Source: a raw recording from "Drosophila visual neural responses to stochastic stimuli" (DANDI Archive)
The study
The authors alter ion channel expression in single neuron types of the Drosophila motion-detection circuit and ask how the timing of excitatory and inhibitory inputs relates to the speed tuning of direction-selective T4 and T5 cells. T4 receives excitation from Mi1 and Tm3 and inhibition from Mi4 and CT1.

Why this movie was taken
The collection records neural responses to visual stimuli in control and manipulated flies. Here a living female fly has RNAi against the calcium channel cacophony in Tm3; controls are separate files. Two-photon imaging (930 nm) of the optic lobe shows Tm3 with the voltage indicator ArcLight, which dims slightly on depolarisation. One grayscale fluorescence panel, 195 frames, 0 to 59.69 s, about 0.31 s apart; each averages 4 raw frames (3193-3972 of 8498), so fast signals are blurred. Times assume 13 Hz; the series header says 3 Hz, taken to be an error. Stimulus content and times in this clip are not stored; scale and orientation are unknown. Frames appear already motion-corrected (black margins or jumps possible), with 1 px smoothing, fixed contrast, gamma 0.8, 2x enlargement and no bleaching correction. Horizontal stripes or uniform flicker are probably stray stimulus light. Voltage signals may be too small to see.

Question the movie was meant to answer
How does the membrane voltage of Tm3 neurons with reduced cacophony behave over time during visual stimulation?

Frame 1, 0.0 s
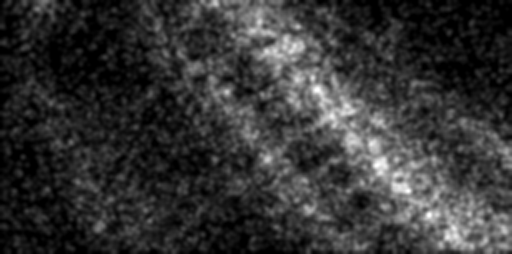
Tm3 neurons carry light-increment signals through the fly's medulla. In other work they receive mainly L1 input, along with some from L5, respond to brightening with graded depolarisation, and excite T4 dendrites in the deepest medulla layer by releasing acetylcholine. T4 combines this with Mi1 excitation and with Mi4 and CT1 inhibition, so the timing of Tm3 voltage should influence the speeds T4 prefers. Cacophony is the pore-forming subunit of the fly's Cav2-type calcium channel. It is best known for triggering transmitter release, but its current could also shape the voltage itself by boosting or prolonging depolarisation and by engaging calcium-dependent potassium channels. The recording asks how Tm3 voltage behaves when RNAi reduces this channel.

ArcLight here outlines Tm3 membrane in layers: one dense, beaded stratum runs beside a weaker parallel one, with sparsely labelled neuropil between them. These are probably arbor layers of many columnar Tm3 cells, with the beads being local clusters of neurites, although I cannot assign layer numbers. Fainter membrane lies on either side. The stronger stratum probably holds more labelled membrane and need not be more hyperpolarised. One frame gives only a baseline; it cannot reveal whether these cells are at rest or responding, nor how far cacophony has been reduced.

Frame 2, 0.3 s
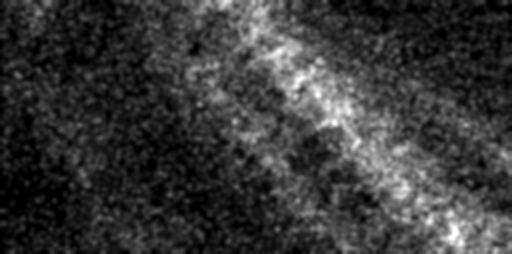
Tm3 shows no voltage change that I can separate from noise and stray light. Its dense arbor layer, the weaker parallel layer and the sparsely labelled neuropil between them all persist. Individual beads do change: some spots in the strong layer fade, and a short thread-like segment stands out at its inner edge. Neurites could not remodel this much in a third of a second, and ArcLight typically changes by only a few percent during visual responses, so photon noise, perhaps with a slight shift in focal depth, is the likelier cause. A real depolarisation should dim the same membrane over several frames.

The strong layer as a whole is about 6% brighter than a moment ago, but poorly labelled tissue has brightened by a similar amount, apart from a darker band across one part of it. Added background light, probably stray light from the stimulus screen, therefore explains the rise better than hyperpolarisation. In other work Tm3 responses to brightening are band-pass, rising and then decaying (PMC7069908), so a brief one could be mostly averaged away here. This interval therefore says nothing yet about how losing cacophony affects Tm3 voltage.

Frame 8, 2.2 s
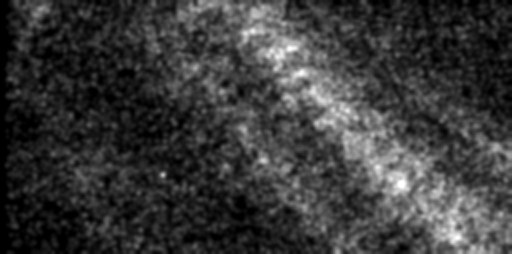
Tm3 shows no sustained voltage change over these two seconds. Its strong arbor layer looks a little duller at 1.2 s, recovers by 1.8 s and is slightly weaker again at 2.2 s, no more than the flicker between neighbouring frames. A few beads keep returning at the same places along this layer, so they are probably real clusters of Tm3 neurites, whereas the finer grain is mostly photon noise.

The weaker layer is now less distinct, and the dark pockets of neuropil between the layers are less sharply bounded. Depolarisation would dim labelled membrane but should not blur those pockets. The brain has more likely moved, perhaps partly in depth, and the dark margin left by motion correction supports a shift.

Brief or few-percent responses, or opposite responses in neighbouring columns, could still be hidden here. Steady average brightness therefore does not show that reducing cacophony has silenced Tm3.

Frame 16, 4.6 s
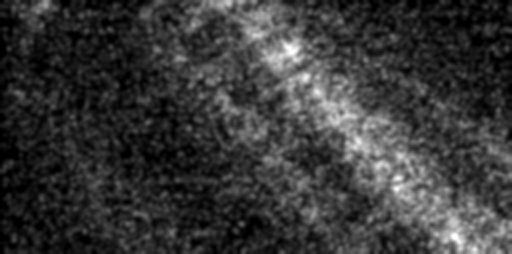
Tm3 membrane dims at the end of this interval, just after the stimulus display appears to pause. Shifting dark bands cross poorly labelled tissue until about 4.3 s and then stop, as expected if a changing visual stimulus was leaking stray light and has given way to a steady screen. At 4.6 s the strong arbor layer is about 6% below its usual level and the weaker layer falls too, while the unlabelled surroundings do not darken. Because ArcLight dims on depolarisation, this could be a brief Tm3 response to the display change. It rests on little more than one frame, the bead clusters at either end stay bright, and the strong layer flickers by nearly 3% between frames anyway, so noise or a small focal shift is not excluded.

The dark neuropil pocket beside this layer regained clear edges by 2.5 s and has persisted, which supports the earlier reading that its blurring came from brain movement. Faint labelled membrane beside the pocket intermittently links the two layers. These links may be Tm3 neurites running along the columns, since each Tm3 sends one main neurite through successive medulla layers, but they are hard to trace in single frames.

The effect of reducing cacophony remains unresolved.

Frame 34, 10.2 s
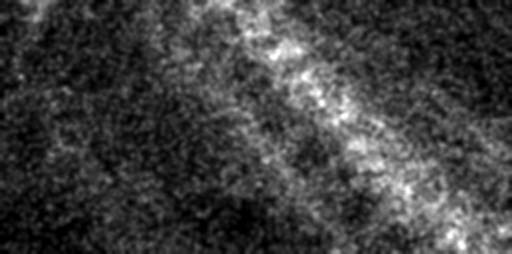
Tm3 voltage again shows no sustained change, and the possible dip at 4.6 s has ended: the strong arbor layer and the weaker one are back near their usual level by 5.2 to 5.5 s. The moving dark bands of stray light are absent from then until about 9.5 s and then return, so the display probably alternates between a changing stimulus and a steady screen. Another dip at 6.5 s falls inside the steady period, which shows that swings of this size can occur without a display change. A brief depolarisation at 4.6 s therefore stays possible but unproven.

Brighter clumps recur at the same places along the strong layer, separated by dimmer gaps. Averaged over these five seconds, thin strands of membrane also cross the neuropil between the two layers like rungs, with dark pockets between them. They are probably Tm3 neurites running along columns, and the clumps probably reflect the same repeat, although neighbouring Tm3 arbors overlap in other work (PMC5435463), so I cannot assign a clump to one cell. A thin thread along the weaker layer at 8.3 s is lost by 9.2 s and is more likely noise or focus than voltage.

The strong layer has not faded over ten seconds, so neither bleaching nor a large, lasting depolarisation is evident. Whether reduced cacophony alters brief responses remains unresolved.

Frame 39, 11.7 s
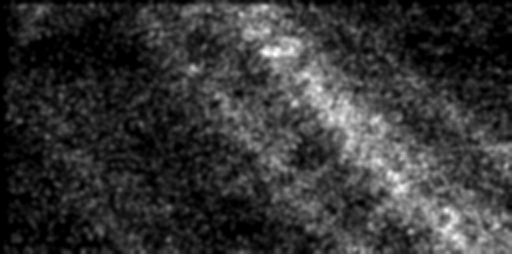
Tm3 still shows no voltage change I can separate from background and movement. By 11.7 s the middle of the strong arbor layer has lost several sharp beads and looks smoother, while the large clump near one end stays bright throughout. This could be depolarisation in some columns, but the bead pattern varies from frame to frame and a dark margin marks a brain shift at 11.7 s, so focus and noise are likelier.

Poorly labelled tissue also darkens in a straight-edged band, clearest at 10.8 and 11.7 s. Such a band ignores the oblique arbor layers and is probably a change in stray stimulus light. If so, the display was active, but this gives neither the stimulus content nor a Tm3 response.

Thin labelled membrane curves around the dark neuropil pocket at 10.5 and 11.1 s, where the strands linking the layers run. The effect of reduced cacophony remains unresolved.

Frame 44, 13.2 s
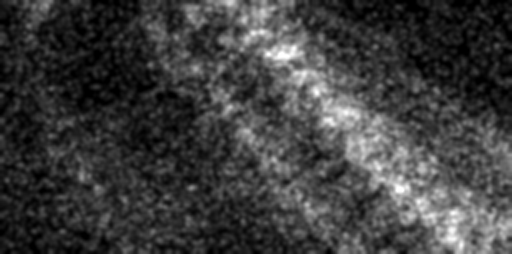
Tm3 shows no sustained voltage change. The middle of its strong arbor layer, smooth at 11.7 s, has regained distinct clumps by 12.3 s and keeps them to 13.2 s, though their shapes differ from frame to frame. ArcLight brightens as a cell repolarises, so recovery from a brief depolarisation is conceivable. However, dark margins show that the brain was shifting at 12.0 and 12.3 s, and a return to focus would sharpen texture in this way, as voltage would not.

By 13.2 s the weaker layer is also more distinct, with several small dark neuropil pockets between it and the strong layer. Faint membrane separating these pockets lies where the strands crossing between the layers run, which fits Tm3 neurites, although no single frame shows one along its whole length.

The darker band in poorly labelled tissue lies at different levels at 12.6, 12.9 and 13.2 s, supporting stray stimulus light rather than anatomy. The effect of reduced cacophony remains unresolved.

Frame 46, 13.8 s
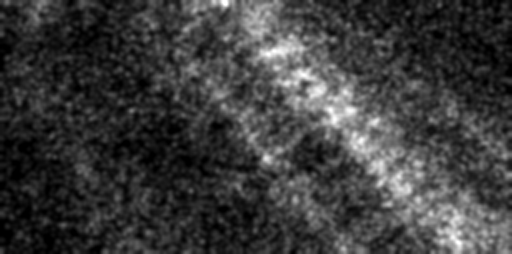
Tm3 shows no voltage change I can separate from noise. Along the strong arbor layer, the clump near one end and the cluster at the other persist, while the stretch between them is smoother at 13.5 s and beaded again at 13.8 s. Depolarisation and recovery could dim and restore ArcLight, but here the bead shapes change rather than the whole stretch dimming together.

By 13.8 s a larger, darker neuropil pocket seems to separate the layers, edged by faint membrane and a bright bead on the weaker layer. This is probably photon noise hiding the thin partitions, because averaging the frames of this interval shows several pockets still divided by linking strands. The pockets are probably spaces filled by unlabelled neurites or glia, and the strands between them Tm3 neurites running along columns.

Tm3 with reduced cacophony shows no large, lasting depolarisation here; smaller or faster responses remain untested.

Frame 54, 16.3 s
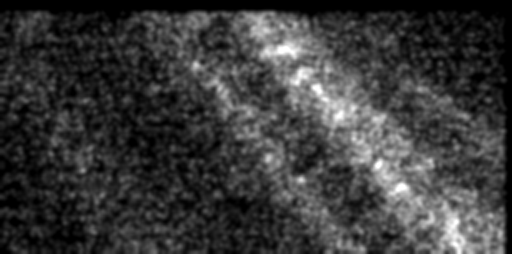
Tm3 dims slightly after the stimulus display appears to pause again. The shifting bands of stray light stop at about 14.5 s. From 14.8 to 15.7 s the strong arbor layer runs 1 to 4% below its usual level, having been about 4% above it at 14.5 s, and it recovers by 16.0 s. The dimming is stronger toward one end of the layer, and the weaker layer dims a little too. ArcLight dims on depolarisation, so this could be a small Tm3 response to the display change, as at 4.6 s, but it is barely larger than the flicker between frames.

The brain also shifts progressively from 15.4 to 16.3 s, as the widening dark margin shows. The strong layer, smooth at 14.8 s, carries compact bright beads by 16.3 s, and the weaker layer stands out more from its surroundings without becoming narrower. Repolarisation and a change in depth could both do this.

At 16.0 and 16.3 s several dark neuropil pockets again lie between the layers, divided by faint membrane that fits Tm3 processes crossing there. A faint strip on the strong layer's other side also recurs and may be a third, sparser Tm3 arbor level. The effect of reduced cacophony remains unresolved.

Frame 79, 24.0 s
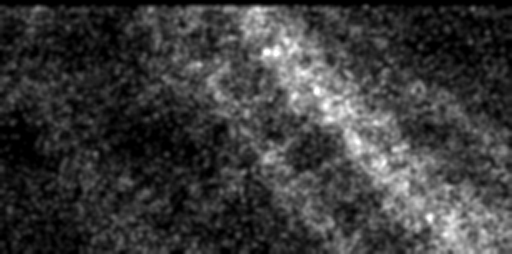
Tm3 shows no sustained voltage change over these eight seconds. The display appears steady until about 19.6 s, when shifting bands of stray light return; no consistent dimming of Tm3 membrane follows, so the start of the changing stimulus gives no response I can see. The strong arbor layer is unusually bright at 23.1 s, but the other layers and poorly labelled tissue brighten with it, so added background light contributes and hyperpolarisation cannot be inferred.

Averaged over these eight seconds, thin strands cross the neuropil between the two main layers at regular intervals, dividing it into rounded dark pockets. Both lie where they lay before, which supports Tm3 neurites running along columns past spaces occupied by unlabelled cells. A compact clump near the strong layer's far end stays recognisable to 22.8 s and breaks into duller grains by 24.0 s, when the side margin also disappears, so focus and noise are likelier than a local voltage change.

The sparse strip on the strong layer's other side recurs through 24.0 s, strengthening the idea of a third Tm3 arbor level.

The strong layer has not faded, so neither bleaching nor lasting depolarisation is evident. Brief responses, and cacophony's effect on them, remain unresolved.

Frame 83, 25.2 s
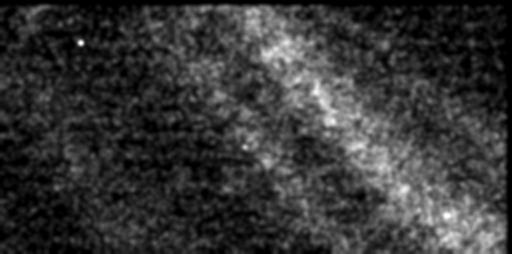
Tm3 membrane dims together at the end of this interval, probably as a depolarisation. The shifting bands of stray light that mark an active display stop at about 24.8 s. The strong arbor layer is about 5% below its usual level at 24.9 s and 8% below at 25.2 s, and the weaker layer dims by a similar fraction. The dip is even along the strong layer, as expected if many columns saw the same display change. Unlabelled tissue beyond the layers does not darken correspondingly, so loss of stray light cannot explain it. The neuropil between the main layers dims too, whereas a loss of focus should fill in its dark pockets. The side margin has returned since 24.6 s, however, so a small change in depth is not excluded.

Tm3 is an ON cell, so a return to a steady screen that brightens part of its field could depolarise it; this is a guess, because the stimulus is not stored.

The fine parallel stripes at 24.9 and 25.2 s are much weaker than the earlier bands and fit a steady screen or scan noise. An isolated bright point in poorly labelled tissue at 25.2 s appears in one frame only and is no evidence of Tm3 activity. Cacophony's effect remains unresolved.

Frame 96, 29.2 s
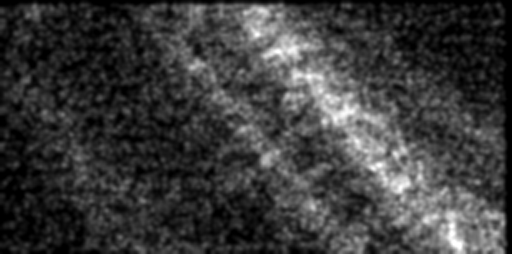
Tm3 stays dimmed and then recovers, completing the event that began when the display paused at about 24.8 s. The strong arbor layer reaches its low near 25.5 s, about 9% below its usual level, is still 5 to 6% down at 26.5 to 26.8 s although its beads are visible again, and returns to baseline by about 27.4 s. The weaker layer follows a similar course. ArcLight responds within tens of milliseconds in other work (PMC3842285), so a depolarisation lasting one to two seconds would be followed faithfully. That duration is long for the transient Tm3 responses described elsewhere. It could reflect a prolonged rebound after the stimulus or an accompanying brain movement, and cacophony cannot be credited without a control.

At 29.2 s the strong layer is crisp and bright, and the weaker layer stands out more than usual. The sparse third strip varies, but no more than it does from frame to frame elsewhere, so I see no sign that one level sharpens while another fades.

A short bright segment in the strong layer's far end recurs at 26.5, 27.1 and 29.2 s, so it is probably a real Tm3 neurite or cluster. Cacophony's effect remains unresolved.

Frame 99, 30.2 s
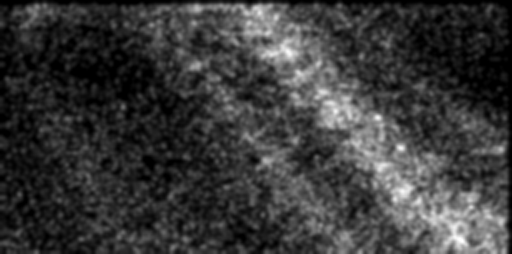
Tm3 shows no voltage change I can separate from noise. Over this second the weaker arbor layer stands out less than at 29.2 s but keeps the same width, and the strong layer looks smoother. The sparse third strip is visible at 29.8 and 30.2 s, about as strong as before. Depolarisation could dim the weaker layer, but a single bright frame at 29.2 s returning to its usual contrast needs only noise, and nothing here requires a tilt between Tm3 levels.

The display probably becomes active again at about 29.9 s, when uneven stray light returns. The strong layer does not dim at that moment, so starting the stimulus gives no visible Tm3 response at this resolution.

The bright segment at the strong layer's far end becomes a compact clump at the same place, so a real cluster of Tm3 neurites is likely there, although its thread-like shape was not stable. The dark neuropil pocket also persists, as expected of a space filled by unlabelled cells. Two bright points on the strong layer's outer edge stand out only at 30.2 s and are probably noise. Cacophony's effect remains unresolved.

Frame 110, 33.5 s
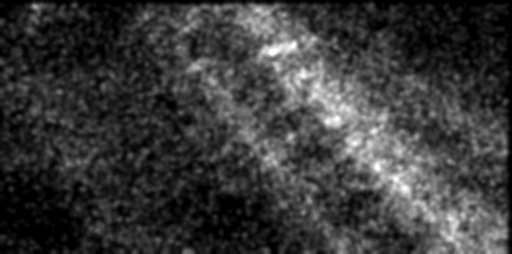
Tm3 shows no sustained voltage change over these three seconds. A bright cluster near one end of its strong arbor layer stays in place from 30.2 s and looks like a short, crisp segment at 33.5 s, while another cluster further along recurs with varying shape. Such fixed positions suggest real groups of Tm3 neurites, with noise and focus altering their outlines. The two bright points on the outer edge at 30.2 s do not persist, as expected of noise.

At 33.5 s the weaker layer and the sparse third strip are both visible, each about as strong as usual, so both arbor levels are sampled together. Neuropil pockets remain between the main layers.

Poorly labelled tissue darkens at different levels at 30.8, 32.0 and 33.5 s, again suggesting changing stray stimulus light and therefore an active display. Tm3 membrane shows no steady dimming while this lasts, though responses to individual stimulus changes would be blurred. Without stimulus timing, brief Tm3 responses and cacophony's effect on them remain unresolved.

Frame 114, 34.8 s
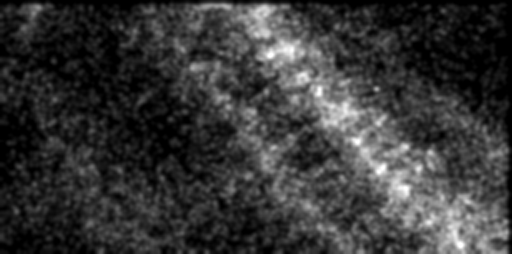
Tm3 shows no voltage change I can separate from noise. Along its strong arbor layer, beads are less distinct at 34.2 s and stand out again by 34.8 s, but they vary individually and the whole stretch neither dims nor recovers together, as a depolarisation shared across columns should make it do. Averaging over a third of a second could still hide brief responses.

The short segment near one end at 33.5 s becomes a rounder clump by 33.8 s and stays at the same place through 34.8 s. Its position therefore probably marks a real group of Tm3 neurites, whereas its thread-like shape was not reliable.

At 34.8 s the weaker layer and the third strip are both visible, with dark neuropil on either side of the strong layer. This again supports three Tm3 arbor levels separated by neuropil where Tm3 membrane is sparse. Cacophony's effect remains unresolved.

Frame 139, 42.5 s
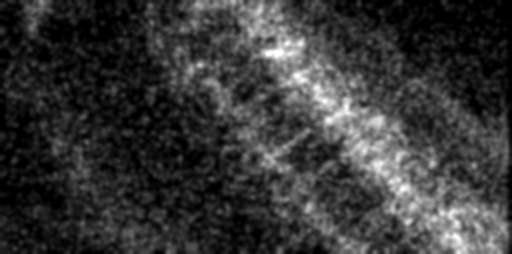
Tm3 dims again soon after the display appears to pause. Shifting stray light stops at about 35.1 s, and the strong arbor layer falls to about 7% below its usual level at 35.4 and 35.7 s, is still 3% down at 36.0 s and recovers by about 36.3 s. The weaker layer dims too, while poorly labelled tissue does not darken. This repeats the sequence at 24.8 s, with a shorter dip, and strengthens the case for a Tm3 depolarisation when the stimulus ends. Movement linked to the display change remains an alternative. The strong layer has its clumps by 37.2 s, and the cluster near one end is still there at 42.5 s.

At 42.5 s a thin strand of labelled membrane runs from the weaker layer toward the strong one, roughly perpendicular to both, with a dark neuropil pocket beside it. The same strand is present when the preceding seconds are averaged, among other regularly placed strands. It is therefore a stable structure, probably a Tm3 neurite running along a column, and single frames show it only when noise allows.

Poorly labelled tissue is also darker at 42.5 s than at 36.0 to 41.2 s, so less stray light may have sharpened the contrast. Cacophony's effect remains unresolved.

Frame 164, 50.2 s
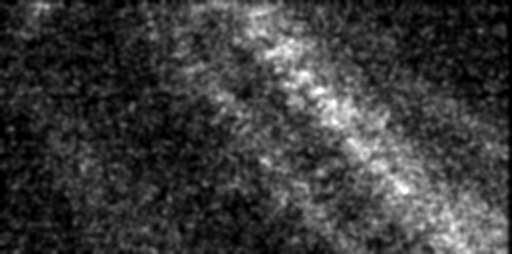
Tm3 dims briefly once more around the time the display appears to pause. Shifting stray light stops at about 45.4 s, and the strong arbor layer is 8% below its usual level at 45.5 s and 2 to 3% below at 45.8 and 46.2 s before recovering. The weaker layer dips less. A brief depolarisation at the end of the stimulus would do this, and it is the pattern seen at 24.8 and 35.1 s. This dip is the weaker kind, however: the deep part lasts one frame, and a similar single-frame drop occurs near 42.8 s while the display is active. At 47.7 s the layer is smoother and only about 2% down, within the usual flicker, and it has compact beads again by 50.2 s.

The strand joining the two layers at 42.5 s is not distinct in single frames by 43.7 s, yet the average of these seconds shows it at the same place with its bright spot on the weaker layer at its foot. The line bordering the neuropil pocket at 46.2 s belongs to the same set of strands. Tm3 neurites probably cross here throughout.

After 50 seconds the strong layer is about as bright as before, so large, lasting depolarisation and marked bleaching remain unlikely. Cacophony's effect on brief responses remains unresolved.

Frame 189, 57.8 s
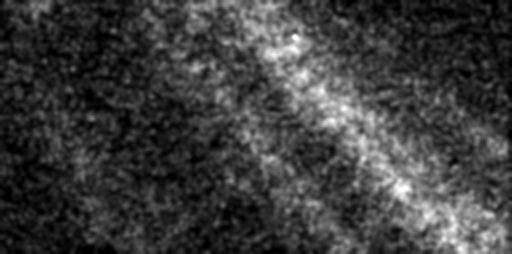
Tm3 dims clearly for about a second just after the display appears to pause. Shifting stray light stops at about 55.6 s, and the strong arbor layer is 4 to 5% below its usual level at 55.7 s, 8% at 56.0 s and 6% at 56.3 s, recovering by 56.6 s. The weaker layer and the neuropil between dim by a similar or larger fraction, while poorly labelled tissue beyond does not darken. This is the third clear dip after the display pauses, with those at 24.8 and 35.1 s, and it probably reports a depolarisation shared across columns. The scatter in size means that movement and noise still contribute. By 57.8 s the strong layer is back to its usual brightness.

A compact spot in this layer stands out at nearly the same place from 54.2 to 56.6 s and is weaker by 57.8 s, which more likely marks a small cluster of Tm3 neurites seen through noise than a local voltage change. The isolated point in poorly labelled tissue at 56.6 s appears once and is probably noise.

The strand seen at 42.5 s persists when these seconds are averaged, supporting a columnar Tm3 neurite.

Nearly a minute of recording argues against large, lasting voltage shifts, but not against brief ones. Measuring cacophony's effect would require true stimulus times and comparison with controls.

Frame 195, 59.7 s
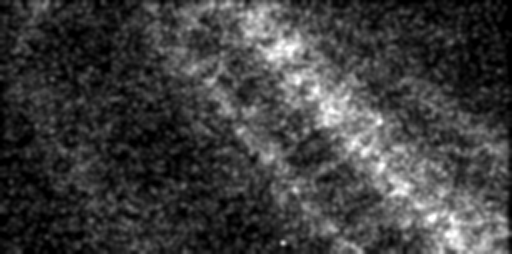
Tm3 ends the recording slightly brighter, with no depolarisation visible in these two seconds. Its strong arbor layer keeps its clump near one end, while the beads along the middle rearrange from frame to frame. By 59.7 s the strong layer is about 6% and the weaker layer about 10% above their usual levels. A more hyperpolarised membrane would brighten ArcLight, but this is one or two frames and the neuropil between the layers brightens as well, so noise or a small shift is as likely. The weaker layer does not become narrower, and the third strip is about as strong as before.

At 58.8 s a straight strand of Tm3 membrane crosses from the weaker to the strong layer between two dark neuropil pockets. It lies further along the layers than the strand at 42.5 s, so these are two members of the same regular set, and averaging shows both. This fits Tm3 neurites running column by column between arbor levels.

The minute shows stable Tm3 layering, no large, lasting voltage shift, and brief dimmings after the display pauses that are probably depolarisations. It cannot show whether reduced cacophony alters them.

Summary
Tm3 neurons carry brightening signals through the medulla. In other work they are cholinergic, follow luminance with transient responses and excite T4 dendrites (PMC7069908, PMC8891015), where the timing of excitation and inhibition shapes speed tuning. Cacophony, reduced here, supports transmitter release and may also shape Tm3 voltage. ArcLight dims when Tm3 depolarises.

The display probably alternated about every five seconds between a changing stimulus and a steady screen: shifting bands of stray light cross poorly labelled tissue at about 0 to 4, 9 to 14, 20 to 25, 30 to 35, 40 to 45 and 50 to 55 s and are absent between. Just after the bands stop, Tm3 membrane dims, on average about 6% in the strong and weaker layers half a second later, recovering in one to two seconds. The dips are clear at 24.9 to 26.8, 35.4 to 36.0 and 55.7 to 56.3 s, and weak or brief at 4.6, 14.8 and 45.5 s. Between them the layering stayed fixed: a dense arbor layer, a weaker parallel one and sparser membrane on either side, with thin strands crossing between the main layers.

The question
The movie answers the question in part. Tm3 neurons with reduced cacophony showed no large, lasting voltage shift; the dense layer changed by only about 1% over the minute, although slow bleaching could mask a small opposite change. They probably depolarised briefly when the changing stimulus ended. Dimming aligned to these six moments is larger than expected by chance, dense and weaker layers share it, unlabelled surroundings do not darken, and fine structure dims with the rest rather than filling in. No consistent change followed stimulus onset.

This remains a probable response, not a proven one. The stimulus times are inferred from stray light, its content is unknown, and movement in depth at the same moments is not excluded. Whole-field measurements of another cacophony-RNAi fly and three control flies, which showed similar alternation (faint in one control), gave no repeated dimming, though they sampled different membrane. No effect can therefore be assigned to cacophony. Averaging over 0.3 s also blurs responses during the stimulus. Unaveraged frames aligned to true stimulus times, with matched controls and a measure of knockdown, are needed.

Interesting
1. Tm3 dims after the stimulus ends rather than when it starts (24.9, 35.4, 55.7 s). A steady screen brightening some columns could depolarise these ON cells, or it could be a rebound. I am fairly confident of the timing, less of the cause. Full-field steps, with a voltage-insensitive membrane label to detect movement, would test this.

2. Tm3 membrane forms parallel levels of unequal density: the dense layer, the weaker one, a third strip on the far side and a fainter, diffuse fourth beyond the weaker layer. These could be separate input and output arbors. I am sure of the two main levels and fairly sure of the others, but not of their layer identity or that all belong to the same cells. Single-cell labelling with a layer marker would help.

3. About nine strands cross between the main layers throughout (single frames show them best at 42.5 and 58.8 s), separated by rounded dark pockets, and bead clusters recur in the dense layer at a similar spacing. This fits one repeat per column, with Tm3 neurites passing unlabelled neurites or glia. I am confident of the structures, less of the column match. Column and glial markers with receptive-field mapping could decide.

